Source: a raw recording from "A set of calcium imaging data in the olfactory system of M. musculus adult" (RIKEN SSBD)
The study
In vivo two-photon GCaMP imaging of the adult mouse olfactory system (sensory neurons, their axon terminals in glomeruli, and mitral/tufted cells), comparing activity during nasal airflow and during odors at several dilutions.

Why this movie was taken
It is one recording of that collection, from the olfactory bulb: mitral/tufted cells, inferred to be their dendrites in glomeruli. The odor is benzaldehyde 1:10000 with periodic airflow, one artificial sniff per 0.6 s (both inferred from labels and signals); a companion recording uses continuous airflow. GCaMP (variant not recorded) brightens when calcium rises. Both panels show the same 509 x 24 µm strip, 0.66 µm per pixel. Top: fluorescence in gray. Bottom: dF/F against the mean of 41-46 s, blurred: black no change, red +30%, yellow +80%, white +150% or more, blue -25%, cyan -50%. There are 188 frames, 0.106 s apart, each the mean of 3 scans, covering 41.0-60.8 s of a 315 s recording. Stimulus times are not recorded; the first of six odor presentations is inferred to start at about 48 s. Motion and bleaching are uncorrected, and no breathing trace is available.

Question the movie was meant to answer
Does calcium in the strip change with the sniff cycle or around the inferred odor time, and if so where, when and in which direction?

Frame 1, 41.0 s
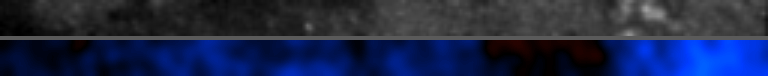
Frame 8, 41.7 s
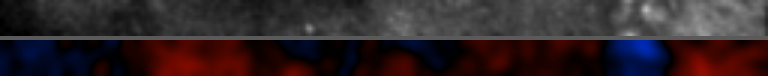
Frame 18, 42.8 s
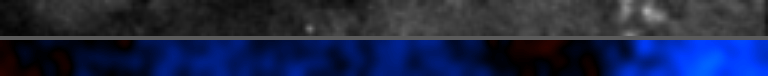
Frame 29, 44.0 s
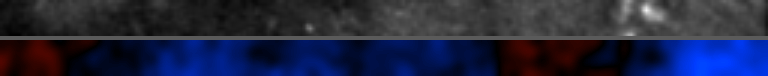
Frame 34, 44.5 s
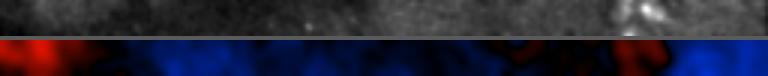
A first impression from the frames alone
The strongest odor responder is the domain that barely follows odorless sniffs, and it keeps its unusual phase in both states. Before and after odor this stretch swings only a few percent and is high when the clusters and far end are low. During odor it reaches 150% or more, and its bursts again start while the far end is in its trough. The shared phase suggests one input path that is weak to airflow and strong to odor. If airflow alone drives the far end, an odor burst about 0.2 s ahead of it is surprising, because odor transduction adds delay. In a 0.6 s cycle, however, 0.2 s early is also 0.4 s late, so this could be a slow response to the previous sniff.

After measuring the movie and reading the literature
Strongest odor patch shows weak, early odorless bumps
In one mouse recording, the olfactory bulb patch that brightens most to benzaldehyde shows only small bumps with odorless air pulses, near the phase of its large odor bursts but up to 0.09 s earlier; the other three odor-responding patches also keep roughly their own phases, so this patch is no exception.

The causal tests (a clean air line, a strip before any benzaldehyde, other sniff intervals, the other five presentations, drug block) cannot be run here. What follows is one domain in one odor presentation.

The strip crosses several domains, probably glomeruli, of mitral/tufted dendrites. The stretch beside the clusters ranks first of seven regions in odor and last of seven in odorless air pulses. This is no general rule, because the left domain ranks second in both.

The weak odorless swing is real. Its phase is 0.331 s in a 0.599 s cycle, and 22 of 22 cycles lie within 0.1 s of it, against 5 of 21 under continuous airflow. All eight parts of the domain agree. Frame averaging barely damps a rhythm this slow and could not create it. Lateral motion is about 0.02 px; axial motion was not measured, and the swing is stronger in the upper half.

The large odor bursts come 0.02-0.09 s later in the cycle than the odorless peaks, then shrink back to the weak swing's phase. So the phase is roughly kept. But this does not set the stretch apart: the left domains and the far end also keep theirs, and by the common sinusoid measure the stretch shifts most of the four odor responders. Nor is it alone in being early in odor, since the left domain rises with it.

Early versus late can be settled for the odor burst. Under continuous airflow there is no preceding sniff rhythm to answer, yet the first burst leads the far end by 0.09 s, as it does by 0.08 s with pulses. It is early, as known latency ranking would predict for a sensitive glomerulus. For the weak swing this remains open.

The swing is probably the domain's own excitation: its waveform peaks upward, unlike inverted neighbors, and its fluctuations lack the negative correlation that a scaled inverse of the clusters predicts (-0.35 expected, +0.01 observed). Against this, its average cycle mirrors the clusters almost exactly (-0.96), so nonlinear inhibition remains possible. Whether excitation comes from airflow or trace benzaldehyde is untested; the nearest paper opened, PMC6597857, reports weak clean-air responses, clean-air suppression and post-odor transients from incomplete clearance. A shared airflow-and-odor pathway is therefore not shown.

What may be left as new is one domain's odorless phase set beside its odor phase. Iwata et al. 2017, the probable source, could not be read and may already contain it.

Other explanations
1. TRACE ODOR in the pulsed air (about 0.35, inside the 0.7). For: the most sensitive domain would respond weakly at near its odor phase; post-odor amplitude 0.09, 0.12, 0.08, 0.06, 0.07; PMC6597857 attributes small post-odor transients to incomplete clearance. Against: pre-odor amplitude shows no clear decay (0.072, 0.074, 0.088, 0.046), though earlier recordings may have left odor. Untested.

2. INHIBITION BY NEIGHBORS (about 0.18). For: fold correlation with clusters -0.96; clean-air suppression is reported. Against: a scaled inverse of the cluster signal predicts a cycle-residual correlation of -0.35 [-0.48 to -0.21], observed +0.01, and the shape differs. This excludes a linear copy of the clusters, not a nonlinear inhibition or one from unseen cells. GABA block untested.

3. MOTION, FOCUS OR BLEED (about 0.05). Against: landmark motion ~0.02 px, same phase in 8 of 8 sub-segments, residual test above. For: amplitude is higher in the top half (4 of 4), and axial motion was not measured.

4. PHASE AGREEMENT IS UNINFORMATIVE (about 0.3). A match within 0.09 s in a 0.6 s cycle arises by chance in about 30% for one domain, and the other three odor responders also stay within 0.08 s by either measure. The match therefore does not single out this domain or prove a shared input.

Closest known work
NEAREST OPENED: PMC6597857 (passages): artificial inhalation and two-photon imaging; clean-air excitation in 9.5% of superficial tufted cells (22/231), clean-air suppression in 21/231, and small post-odor transients from incomplete clearance. Same: weak clean-air responses and both live rivals. Left as new: one domain's odorless phase measured beside its odor phase; the passages read make no such comparison.

Iwata et al. 2017 (no PMC text, NOT opened): probable source; by citing papers, glomerulus-specific airflow oscillation and odor phase coding. It may already contain this comparison.

PMC12236928 (passages): most sensitive glomeruli are activated earliest at low and high concentration. Same: a strong responder that leads. Differs: no odorless phase in the passages.

PMC13116878 (passages): basal glomerular activity depends on airflow and slightly on ambient odor. Differs: no sniff phase in the passages.

PMC7378796 (passages): baseline sniff-locking in sensory axons and bulb cells. Differs: baseline only in the passages.

PMC8578712 (passages): onset latency little changed by GABA-B block. PMC8369031: nothing relevant in the passages. PMC12506969 (passages): used for its account of the source.

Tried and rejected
'Keeps its phase' as distinctive: rejected, it shifts most of 4 responders by sinusoid fit. 'Uniquely early in odor': rejected, L1 rises with it. General inverse of odor and airflow strength: not supported, L1 is 2nd of 7 in both. Linear inverse of clusters as source of the weak swing: rejected. Exact antiphase with far end: rejected, lag 0.21 s, not 0.30 s. 'About 50-fold' in my first draft: corrected to about 28-fold. Cluster shift tracking failed (outliers to 17 px); the spot was used.

Processing check: 3-scan averaging only damps a 0.6 s rhythm to 0.95 and its second harmonic to 0.81; it cannot make a phase, but limits single peaks to roughly +/-0.05 s. Row averaging is not the source: 8 of 8 sub-segments agree. Clipping (frames 87, 92, 93) lowers amplitude and can blur two burst peaks. The 41-46 s baseline sets gain, not phase. Seeing only the first presentation limits the odor phase to 4 large bursts. L1 reaches 3.2 in the companion movie, so exact strength ratios depend on offset. A check was an empty script.

